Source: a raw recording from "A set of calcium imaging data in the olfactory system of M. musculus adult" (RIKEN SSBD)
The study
In vivo two-photon GCaMP imaging of the adult mouse olfactory system, from sensory neurons to mitral/tufted (M/T) cells, comparing activity during nasal airflow and during odors at several dilutions.

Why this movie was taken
It is one of a series of odor recordings. A living, tracheotomized mouse receives artificial sniffing (one cycle per 0.6 s, inferred) and phenethylamine at 1:1000 (dilution inferred from the file name). GCaMP3 (brighter when calcium rises) is in M/T cells; the signal is inferred to be from their dendrites in glomeruli. Both panels show the same 509 x 509 µm field, 1.99 µm per pixel. Left: gray fluorescence, fixed contrast. Right: dF/F against the mean of 48-53 s: black no change, red +30%, yellow +80%, white +150% or more, blue -25%, cyan -50%. 88 frames, 0.429 s apart (3-frame running mean), cover 39.9-77.3 s of an 81 s recording. Stimulus times are not recorded; onset near 55 s is only inferred from sampled trials of the series. No motion or bleaching correction; sniffs are not resolved and fast flicker may be aliasing.

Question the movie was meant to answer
Does fluorescence in this field change around the inferred odor time, and if so where, when, in which direction and for how long?

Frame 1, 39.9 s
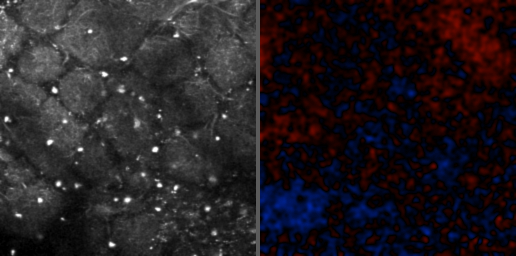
The mitral and tufted (M/T) cells of this olfactory bulb are in their pre-odor state, driven at most by artificial sniffing and ongoing circuit activity. The rounded, finely textured domains, mostly about 80-120 µm across, fit glomeruli, where GCaMP3-filled M/T dendritic tufts branch; the dim gaps between them probably hold unlabelled periglomerular cells, glia and vessels. Thin processes cross some borders, while the compact bright spots cannot be identified from this frame.

From other work, sensory neurons expressing the same odorant receptor converge on the same glomeruli and release glutamate onto M/T tufts. Local interneurons then shape that drive, so an odor can raise calcium in some glomeruli and lower it in others. Airflow alone can also excite sensory neurons mechanically. Phenethylamine, an amine known to engage trace amine-associated receptors, will test which glomeruli depart from this sniffing state.

Activity is not perfectly uniform now: one glomerulus-sized territory near the field's edge sits modestly above its later 48-53 s reference, and a glomerulus at the opposite corner sits modestly below. Because this precedes the inferred odor time, it probably reflects slow spontaneous or airflow-driven fluctuation, though focal drift or bleaching could contribute. Elsewhere the small mixed deviations look like noise.

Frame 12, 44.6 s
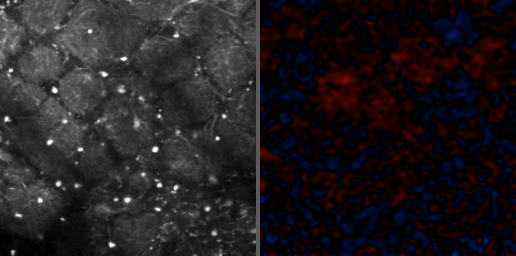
The M/T tufts are fluctuating glomerulus by glomerulus without any sustained, field-wide response, as expected before the inferred odor time. The corner glomerulus that began about 6% below reference rises to about 5% above it within a second, returns near it, then is weakly raised again around 43.8 s. The opposite territory loses its early elevation, partly regains it, and now includes a small patch below reference. The strongest event is smaller than a glomerulus: a patch just right of the round glomerulus left of centre reaches about 13% at 42.9 s and is gone a second later, perhaps one cell or dendrite. The round glomerulus itself has just become brighter, by about 7%.

My earlier "slow" was wrong: these sign changes take about a second, which makes bleaching unlikely, and the steady dendritic texture argues against large focal shifts. Because different glomeruli change at different times, local bursts of M/T activity, driven by spontaneous or airflow-evoked sensory input and shaped by interneurons, are a plausible cause. Aliased sniff-locked calcium could look similar, so this flicker sets the background an odor response must exceed.

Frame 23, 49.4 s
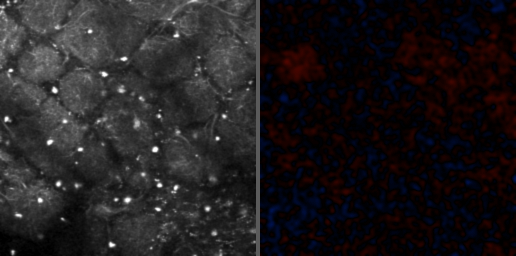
The M/T cells are still in their baseline state, with brief calcium changes in single glomeruli and no lasting response. The rise in the round glomerulus left of centre was transient: its tuft signal is back near reference by 45.5 s and slightly below it at 48.5 s. Its upper-left neighbour then dips at 47.6 s and stands modestly above reference at 49.4 s, by less than about 30%, while the first glomerulus stays near zero. Glomeruli in the upper right are weakly raised again.

The newly raised patch matches one glomerulus's outline, so its tufts are probably changing together. In other work, sister M/T cells share sensory input and are coupled by gap junctions and glutamate spillover, which can synchronise them. Neighbours changing at different times argues against a common cause such as tissue movement, though aliased sniff-locked activity remains possible. The running mean spans about 1.3 s, so the underlying calcium events may be shorter than they appear.

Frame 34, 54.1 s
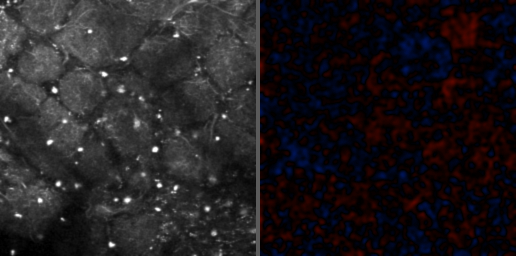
The M/T cells still show no field-wide response, but one glomerulus now holds its activity longer than most earlier flickers. The rise in the upper-left glomerulus has ended by 50.2 s. A small glomerulus near the top right, slightly below reference at 51.1 s, is clearly raised by 51.9 s, peaks near 11% at 53.7 s and is still about 6% up at 54.1 s. This outlasts the 1.3 s averaging window, so its tufts probably receive prolonged or repeated input.

The larger glomerulus beside it falls about 5% below reference across most of its outline at 52.8-53.2 s and has partly recovered by 54.1 s. Opposite changes in neighbours argue against a common focal shift. Interneuron-mediated lateral inhibition could explain them, but so could independent loss of excitatory drive; the dip may also be exaggerated because this glomerulus was mildly raised within the reference window.

Both changes precede the inferred odor onset, so they are probably ongoing activity, although an early odor response cannot be excluded.

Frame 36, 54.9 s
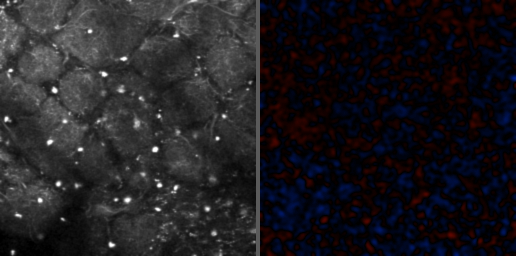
The M/T cells have returned close to baseline, and no odor response is visible yet. The small top-right glomerulus loses most of its elevation by 54.5 s and has no coherent signal at 54.9 s. Its larger neighbour's dip shrinks to a few patches, then disappears, so the opposed pair relaxes within about a second. The tufts' extra drive has probably stopped, leaving calcium to be cleared, though indicator decay and the 1.3 s averaging hide the true speed.

Ending together fits a shared circuit process such as lateral inhibition, but a single coincidence cannot show a link. The early odor response I left open is now less likely, because this episode fades just as odor is inferred to arrive.

Weak decreases in the lower-left glomerulus and weak increases in tufts above it remain within earlier flicker. If odor is arriving, its receptor-driven input has not yet visibly recruited these tufts.

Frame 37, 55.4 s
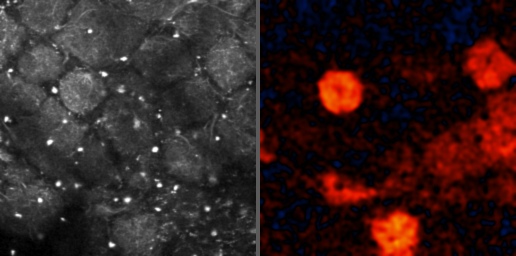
The M/T tufts now respond strongly in a selected set of glomeruli, almost certainly to phenethylamine. Between 54.9 and 55.4 s, the round glomerulus left of centre and the bottom one rise by about 40%, and the one at the upper right by about 25%, far beyond earlier flicker. A band of tufts between the first two rises by about 20%, and a broad territory along the right edge by about 20%, more weakly toward the centre. Sharp glomerular borders and near-baseline neighbours argue against movement.

Sensory axons carrying phenethylamine-sensitive receptors are probably releasing glutamate onto these tufts, letting calcium in through glutamate receptors and voltage-gated channels. In other work TAAR4 glomeruli are the most sensitive to this amine, with TAAR3 about eight-fold less so (PMC6056506); so many active glomeruli suggest that less sensitive receptors are engaged too. Averaging hides an abrupt onset: the bottom glomerulus's step implies that its underlying signal was near full size within one frame.

The field is probably scanned row by row over 0.43 s, and nothing near the top has risen yet, so those tufts may have been sampled just before odor arrived. Their silence is not evidence of slower input, and the weak decreases there establish no inhibition.

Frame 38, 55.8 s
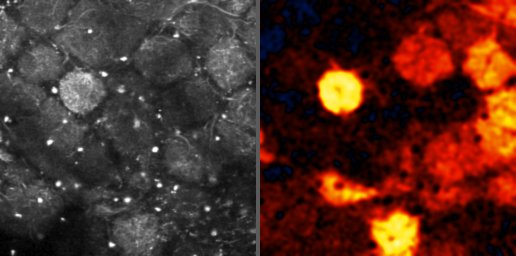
The M/T response to phenethylamine is both growing and appearing in more glomeruli. Tufts in the round glomerulus left of centre reach about 100% above reference and those in the bottom one about 90%. Those along the right edge climb from about 20% to 50-60%, drawing level with their upper-right neighbour. A large glomerulus left of that neighbour, near baseline at 55.4 s, now stands almost 30% up across its whole outline, and tufts in the top-right corner jump to about 40%.

The corner's apparent delay may be only the scan, which probably passed the top rows before odor arrived. The large glomerulus is different: its upper-right neighbour lies at the same height in the scan and rose a frame earlier, so its lag is probably real, though short. In two repeat trials it starts in the same frame as that neighbour, so the lag is probably below about 0.4 s, as slightly less sensitive input or brief interneuron inhibition could produce.

The right-edge signal now shows strong, bordered domains, so spillover or out-of-focus light is unlikely to be its main source; the weaker zone toward the centre remains ambiguous. The territory below the large glomerulus stays near reference, so activation is still selective. The weak decreases near the top have mostly disappeared, giving no sign of sustained inhibition.

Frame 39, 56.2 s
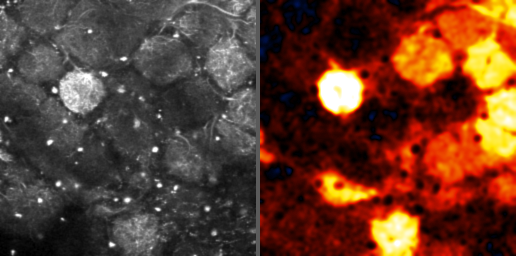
The M/T response to phenethylamine is still strengthening on the averaged display, and glomeruli now differ clearly in size. Tufts in the round glomerulus left of centre climb from about 100% to the display's 150% ceiling, and the bottom one reaches about 120%. Those along the right edge and in the upper-right glomerulus reach roughly 95-115%, and the large glomerulus doubles to nearly 60%. A glomerulus above and between these two rises from under 20% to about 43%. The band of tufts between the round and bottom glomeruli gains from about 48% to 69%.

Each glomerulus's strength probably reflects its receptor's sensitivity, shaped by local inhibition. However, a three-frame mean turns even a step into a three-frame ramp, so much of this growth may be averaging: the bottom glomerulus and the band rise much as a sudden step would, and their drive may already be level. Glomeruli near the top start their ramp one frame later because of the row-by-row scan, so their later growth is not yet evidence of slower input.

Thin processes leaving several active glomeruli brighten too, probably apical dendrites carrying back-propagating spikes. The ambiguous zone toward the centre, now about 42%, partly matches a glomerulus's outline, favouring weak direct input. The territory below the large glomerulus stays near baseline.

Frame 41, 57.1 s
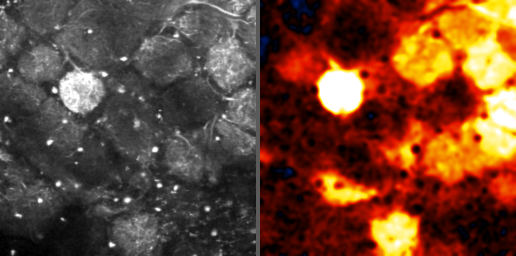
The M/T response to phenethylamine is splitting into tufts that have levelled off and tufts still gaining calcium. The bottom glomerulus and the band near it hold steady or slip slightly, so their sensory drive is probably balanced by calcium clearance, receptor adaptation or inhibition. The large upper glomerulus touches about 80% at 56.7 s and has already slipped to 70%, and the right-edge tufts level off near 120-140%, at the ceiling in places. Because the upper rows were probably scanned before odor arrived, even a sudden step there would finish its averaged ramp only at about 56.7 s.

Growth beyond that time is real. A small wedge of tufts beside the territory toward the centre climbs from about 40% to 80%, that territory grows from 42% to 61% across a clearer glomerular outline, and the round glomerulus's upper-left neighbour rises from 8% to nearly 30%. Drive to these tufts may build over successive sniffs. The neighbour flickered by only about 6% before odor, so late recruitment is already likely. The round glomerulus is at the display ceiling throughout; its uncapped fluorescence suggests a rise near 200%.

The territory below the large upper glomerulus remains near baseline, and no response-linked inhibition appears.

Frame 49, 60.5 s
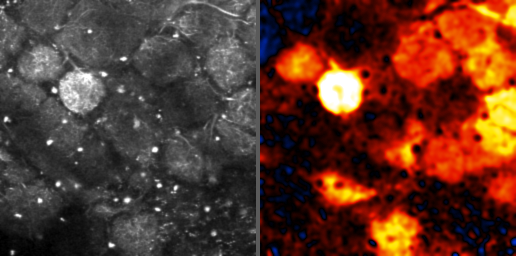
The M/T response to phenethylamine has passed its peak in most glomeruli while a late one is still building. From about 57.5 s, the large upper glomerulus slides from roughly 60% to 36% and the territory toward the centre from 54% to 36%. The right-edge tufts fade from about 110-135% to 75-90%. The round glomerulus stays near the display ceiling longest, but its uncapped fluorescence shows that it has been falling too. The band near the bottom glomerulus and the small wedge beside the central territory lose only about a fifth to a quarter of their signal, against a third or more elsewhere, so bleaching or defocus is an unlikely cause.

The round glomerulus's upper-left neighbour rises from 34% to about 53%, with one brief dip, so persistence now favours true late recruitment. Its growth suggests odor-driven activity continues, with receptor adaptation or growing inhibition probably weakening early responders, though odor offset cannot be excluded.

Tufts in the upper-left corner stay about 4-6% below reference across a widening area. This is the first candidate for sustained inhibition, but its depth is close to pre-odor flicker, and drift or lost spontaneous drive could also explain it.

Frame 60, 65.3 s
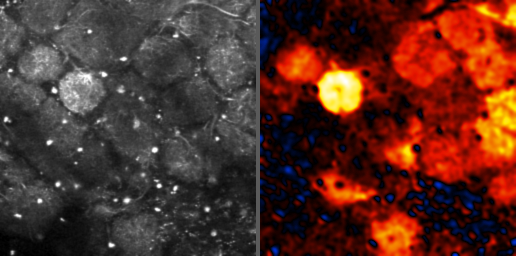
The M/T response to phenethylamine is now declining slowly, with most of the recruited glomeruli still active. The round glomerulus drops below the 150% ceiling throughout, to roughly 110%, the bottom one slips from about 70% to 42%, and the late upper-left neighbour has turned over, from about 50% to 40%. GCaMP3 signals usually decay within about a second once firing stops, so this multi-second fade suggests continued, weakening sensory drive, probably through receptor adaptation, inhibition or lingering odor. The wedge beside the central territory barely fades, so the decline is not uniform.

The territory below the large upper glomerulus, which I had called unresponsive, creeps up to about 15-20%. Spillover light should fade with its neighbours, so weak late excitation is plausible.

The upper-left corner's dip shrinks, weakening the case for sustained inhibition there. A dim zone below the central territory instead falls slightly below reference from about 61.4 s and stays there; inhibition is possible, but its low fluorescence makes drift or bleaching hard to exclude.

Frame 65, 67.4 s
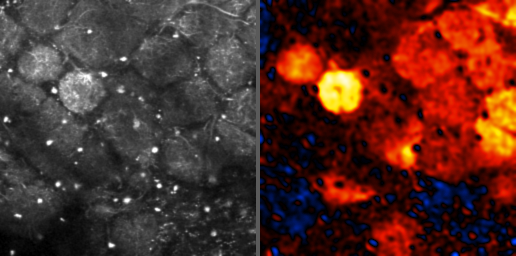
The M/T response to phenethylamine no longer follows one decline: some tufts hold, some gain and some abruptly lose calcium. The right-edge tufts and wedge stay nearly steady, and the round glomerulus fluctuates around 100-115%. The territory below the large upper glomerulus climbs from about 15% to 26%, matching its outline while the large glomerulus does not rise, which strengthens weak late excitation over spillover. The upper-left neighbour's "turnover" was premature, since it regains about 50%. Sensory input therefore probably persists through 67.0 s.

At 67.4 s the bottom glomerulus falls from about 42% to 22% in one step, the band near it and a small glomerulus low on the right edge also drop, and the lower-left glomerulus and the dim zone go further below reference. Averaging dilutes each new frame, so the bottom glomerulus's newest underlying signal must be near zero. The loss is confined to the lower field, which is probably scanned last within each frame, so it may be the first glimpse of a loss that began mid-frame rather than a loss special to these tufts. Stable compact spots make movement or defocus unlikely; a lapse in drive, odor offset or shared inhibition could explain it.

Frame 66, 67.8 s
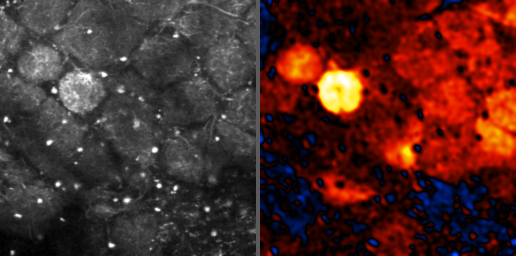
The M/T tufts are now losing calcium across most of the odor-recruited glomeruli. In one step, the right-edge tufts fall from about 60-64% to 42-52%, the large upper glomerulus from 29% to 21%, the upper-right glomerulus from 36% to 25% and the top-right corner from about 50% to 30%. The bottom glomerulus keeps sinking, to 13%, so the 67.4 s drop was not a single-frame lapse. The lower field led by one frame, as expected if the same abrupt loss was caught first by the rows scanned last; a true lower-to-upper sequence is therefore not established.

The late-responding territory reaches about 30% although its neighbours fall, and the wedge and the upper-left neighbour hold. The round glomerulus even gains, from about 99% to 115%. This contrast makes local movement or defocus a poor explanation.

Sensory input to the fading glomeruli is probably ending, or inhibition there is growing. In two repeat trials a similar collapse comes within about half a second of this time, which favours a timed event such as odor clearing, with some receptors still driven by residual molecules. Release from inhibition as neighbours fall silent could help explain the round glomerulus's gain.

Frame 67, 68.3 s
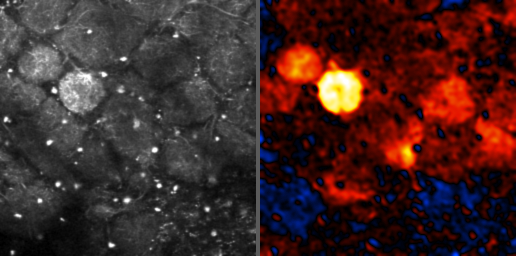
The M/T tufts are now rapidly losing calcium in most odor-recruited glomeruli, leaving a few active. The upper right-edge glomerulus collapses from about 42% to 15%, its lower neighbour falls from 52% to 33%, the large upper glomerulus reaches about 10%, and the bottom one is back at baseline. Small patches in the top-right corner fall below reference. Because each step replaces only one of three averaged frames, the newest underlying signal must be far lower, so abrupt loss of drive, added inhibition or both is likelier than continued slow adaptation.

The late-responding territory holds at about 33%, exposed as one bordered glomerulus amid fading neighbours; the wedge and upper-left neighbour also persist, and the round glomerulus stays near 120%. This contrast argues against defocus. Odor clearance is now more plausible, but persistence does not simply follow strength: this late, weak responder outlasts stronger ones. Slow receptor deactivation or recurrent dendritic excitation might sustain it.

Tufts that barely responded to odor now gain: a glomerulus at the upper-left corner rises from about 3% at 67.4 s to 10%, and one at the left edge from 9% to 18%. An off-response or release from inhibition is possible. The lower-left glomerulus instead dips more uniformly, by about 6%, so inhibition or lost baseline drive remains possible there.

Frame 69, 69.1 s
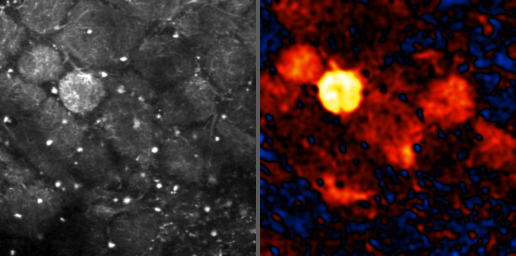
The M/T tufts in the upper right are ending their odor response and dropping below their pre-odor level. The upper right-edge glomerulus goes from about 15% above reference to 5% below it, the upper-right glomerulus slips to about 3% below, and the large upper glomerulus, now about 6% up, keeps only scattered low patches. Loss of drive alone should return calcium to baseline, so undershoot suggests post-excitatory inhibition, perhaps from granule or periglomerular cells, or adapted sensory input. In other work, suppressed M/T calcium during odor was nearly always matched by less glutamate input (PMC8059884), which favours reduced input. It may be exaggerated because upper-right tufts were weakly active within the reference window.

The lower right-edge tufts fade more gradually, to about 20%, and the wedge finally weakens, from 63% to 46%. The late-responding territory still holds, sharply bordered beside the undershooting glomerulus, and the round glomerulus stays near 115%.

Meanwhile the lower-left glomerulus and the dim zone move back toward reference, the band near the bottom glomerulus regains from 18% to 25%, and the upper-left corner glomerulus rises to 13%. The central territory keeps sinking, to about 3%. These opposite changes argue against uniform drift and suggest that any inhibition in the lower field was temporary.

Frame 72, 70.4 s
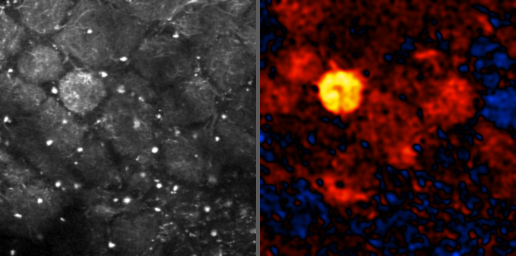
The M/T tufts of the upper right-edge glomerulus sink further below their pre-odor level, while the glomeruli still active fade together. The deficit fills almost the whole outline and reaches about 11% below reference, stopping at borders with two neighbours that remain raised. The averages at 69.1 and 70.4 s share no raw frames, so this undershoot is sustained, strengthening the case for inhibition or adapted baseline input. The large upper glomerulus instead stays about 8% above reference and its patches of deficit shrink, so undershoot there was probably only flicker.

The late-responding territory finally declines, from about 32% to 23%, as do the wedge, the lower right-edge tufts and the upper-left neighbour; the round glomerulus falls from about 115% to 80%. This loss, slower than the 68.3 s collapse, fits waning sensory drive as odor clears or receptors deactivate, with adaptation still possible.

The upper-left corner glomerulus, which did not join the odor response, holds its new rise at about 15%, longer than its pre-odor flickers. The lower-left glomerulus stays within about 3% of reference, so it shows no sustained inhibition.

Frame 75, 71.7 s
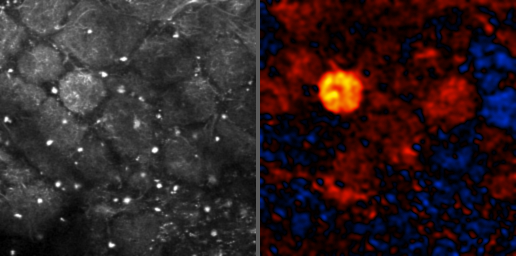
The M/T tufts keep relaxing from the odor response, and the below-baseline state is spreading to more glomeruli. The round glomerulus falls from about 80% to 59%, its upper-left neighbour from 23% to 14%, and the late-responding territory and lower right-edge tufts fade gradually too. This shared decline fits waning sensory drive, with no second abrupt collapse.

The upper right-edge glomerulus stays about 12% below reference, while deficits in the tufts above it merge into broader patches, about 6% below. The central territory, below the late-responding one and raised about 60% early in the odor response, goes from scattered patches at 70.4 s to a weak, coherent deficit of about 4% by 71.7 s. It is thus another recruited glomerulus passing below baseline. Inhibition outlasting excitation, or reduced baseline input after adaptation, could lower calcium in these tufts. Compact spots keep their position and brightness within a few per cent, so defocus or bleaching can contribute to the shallowest deficits only.

The upper-left corner glomerulus remains about 13% above reference, opposite in sign to these deficits. The lower-left glomerulus moves only about 2% either way, favouring fluctuation over sustained inhibition there.

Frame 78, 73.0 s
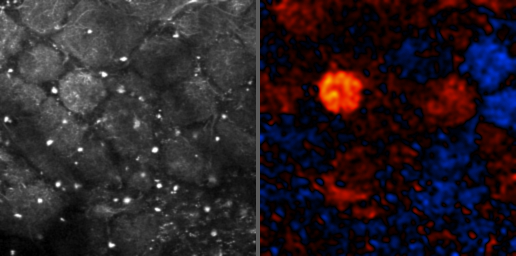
The M/T tufts of more odor-recruited glomeruli are passing from fading excitation to below their pre-odor level. The upper-right glomerulus, an early responder, goes from merged patches to a nearly complete deficit of about 13%, matching its lower neighbour. The large upper glomerulus falls from about 7% above reference to a weak deficit of about 3% at 73.0 s, still close to pre-odor flicker.

Meanwhile, the round glomerulus falls from about 59% to 42%, its upper-left neighbour nears baseline, and the wedge loses most of its signal. The late-responding territory declines only slightly, to about 14%, still bordered by deficits. Waning sensory drive fits the fading, while lingering inhibition or adapted baseline input could carry tufts below reference.

The central territory below it also dips more coherently, to about 6% below reference. Sharp borders favour glomerular activity over defocus, and the upper-left corner glomerulus, still about 11% raised, argues against field-wide bleaching; the faint, widespread losses elsewhere could include drift.

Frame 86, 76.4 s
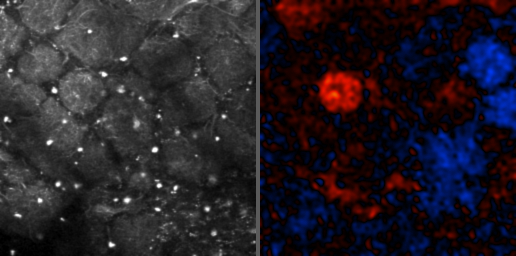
The M/T response to phenethylamine is nearly over, with the strongest glomerulus outlasting the rest while selected neighbours remain below their pre-odor level. The round glomerulus fades from about 42% to 23%, whereas the late-responding territory holds near 11-14% until 75.2 s and then drops to about 6% by 76.0 s. The lower right-edge tufts also fade to baseline. Sensory drive is probably failing at different times in different glomeruli, through odor clearance, receptor deactivation or adaptation.

The two upper-right glomeruli reach about 15% below reference, and the central territory's deficit below the late one becomes deeper and more continuous, about 11%. Undershoot lasting many seconds is longer than a brief inhibitory rebound would suggest, so adapted baseline input or prolonged inhibition is likelier. Compact spots have dimmed by only about 3%, and the upper-left corner glomerulus stays about 11% above reference, so field-wide bleaching cannot account for these deficits.

A small cluster of tufts near the bottom glomerulus rises from about 4% to 12-14% after 73.9 s and persists, probably local ongoing activity rather than renewed odor drive.

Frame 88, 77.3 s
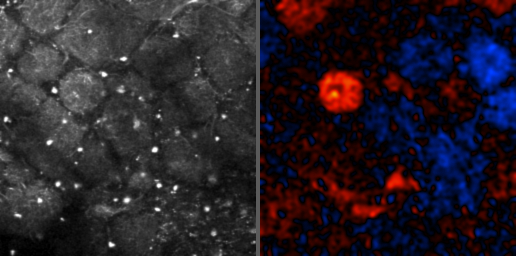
The M/T cells end the recording in a mixed state of one lingering response, persistent deficits and renewed local fluctuation, rather than a clean return to baseline. The round glomerulus stops fading and edges up from about 23% to 30%, so its tufts probably still receive sensory or ongoing drive; calcium clearance alone would keep lowering the signal. In two repeat trials it is back near baseline by this time, so the lingering may belong to this trial. The late-responding territory breaks into weak patches.

The two upper-right glomeruli stay about 15-17% below reference, the central territory about 10%, and the large upper glomerulus returns to a coherent weak deficit of about 6%. However, the small cluster near the bottom glomerulus strengthens to about 24%, the upper-left corner glomerulus is still about 14% up, and the lower-left glomerulus crosses from below to above reference, which uniform bleaching cannot explain. Resumed spontaneous or airflow-driven activity is likely for the newer rises.

A new weak deficit below and beside the round glomerulus appears mainly in the last average, so it may be flicker. The recording stops too early to show when the undershoots recover.

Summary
Sensory axons carrying the same odorant receptor converge on the same glomeruli and drive M/T tufts, while interneurons shape the output (known from other work). At 39.9-54.9 s, single glomeruli fluctuated briefly in both directions, by about 10% or less, probably from spontaneous or airflow-driven input. By 55.4 s, selected glomeruli rose sharply, almost certainly to phenethylamine, and nearly all the strong responders had joined within about a frame. The round glomerulus left of centre passed 150% by 56.7 s.

Most tufts peaked around 56-58 s, while the round glomerulus's upper-left neighbour built up until about 60 s. A slow decline followed, probably reflecting adaptation, inhibition or both. At 67.4-69.1 s, many tufts on the right and the bottom glomerulus lost calcium abruptly, as in two repeat trials, consistent with odor clearance, although offset time is unrecorded. The territory below the large upper glomerulus instead strengthened late, to about 33%, and faded after about 69 s. A glomerulus at the upper-left corner, silent during odor, rose to 10-15% and stayed up. Two upper-right responders and the central territory sank to 10-17% below reference. At 77.3 s the round glomerulus remained about 30% up, while other glomeruli fluctuated again.

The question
Yes, fluorescence changes, and the movie answers most of the question clearly. The main response is an increase first visible at 55.4 s, close to the inferred odor onset, in sharply bordered glomeruli (55.4 and 65.3 s). Most lasted about 12-15 s; the round glomerulus stayed raised for at least 22 s, to the end. Decreases came later: one upper-right glomerulus from about 69 s, its neighbour and the central territory more clearly from about 72-73 s (69.1 and 77.3 s). Repeat trials show the same onset, collapse and undershoots.

The answer is partial for cause and exact timing. Stimulus times are missing, averaging blurs onset by about a second, and there is no blank trial. Glomerular order within about 0.4 s cannot be read directly, because the field is probably scanned row by row: lower glomeruli seem to lead both onset and collapse. Compact spots moved by less than a micron and dimmed by about 3%, so drift and bleaching threaten only the shallowest deficits; the short reference window also limits these.

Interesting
1. The territory below the large upper glomerulus responded late, strengthening at 65-68 s and outlasting stronger neighbours (69.1 s). It could receive low-sensitivity input or be released from inhibition. Late timing: fairly sure, though weaker in the repeats (about 17% and 11%); cause: unsure. Test: repeat with varied odor duration and dilution, imaging sensory axons, then block GABA receptors.

2. Three responders fell below reference for about 5-8 s, yet the round glomerulus stayed raised and the upper-left corner glomerulus gained. Prolonged inhibition or adapted airflow input could explain the undershoot; in other work, suppressed M/T calcium during odor usually follows reduced glutamate input (PMC8059884). Undershoot: fairly sure; mechanism: unsure. Test: longer recordings and blank trials, with airflow stopped, imaging glutamate release alongside calcium.

3. The collapse at 67.4-69.1 s was abrupt but spared some glomeruli. Odor offset might end drive at different speeds for different receptors, or inhibition might be selective. Pattern: fairly sure; link to offset: likely, since all three trials collapse about 12 s after onset. Test: record valve timing and odor concentration, and image axons and M/T tufts together at a faster rate.

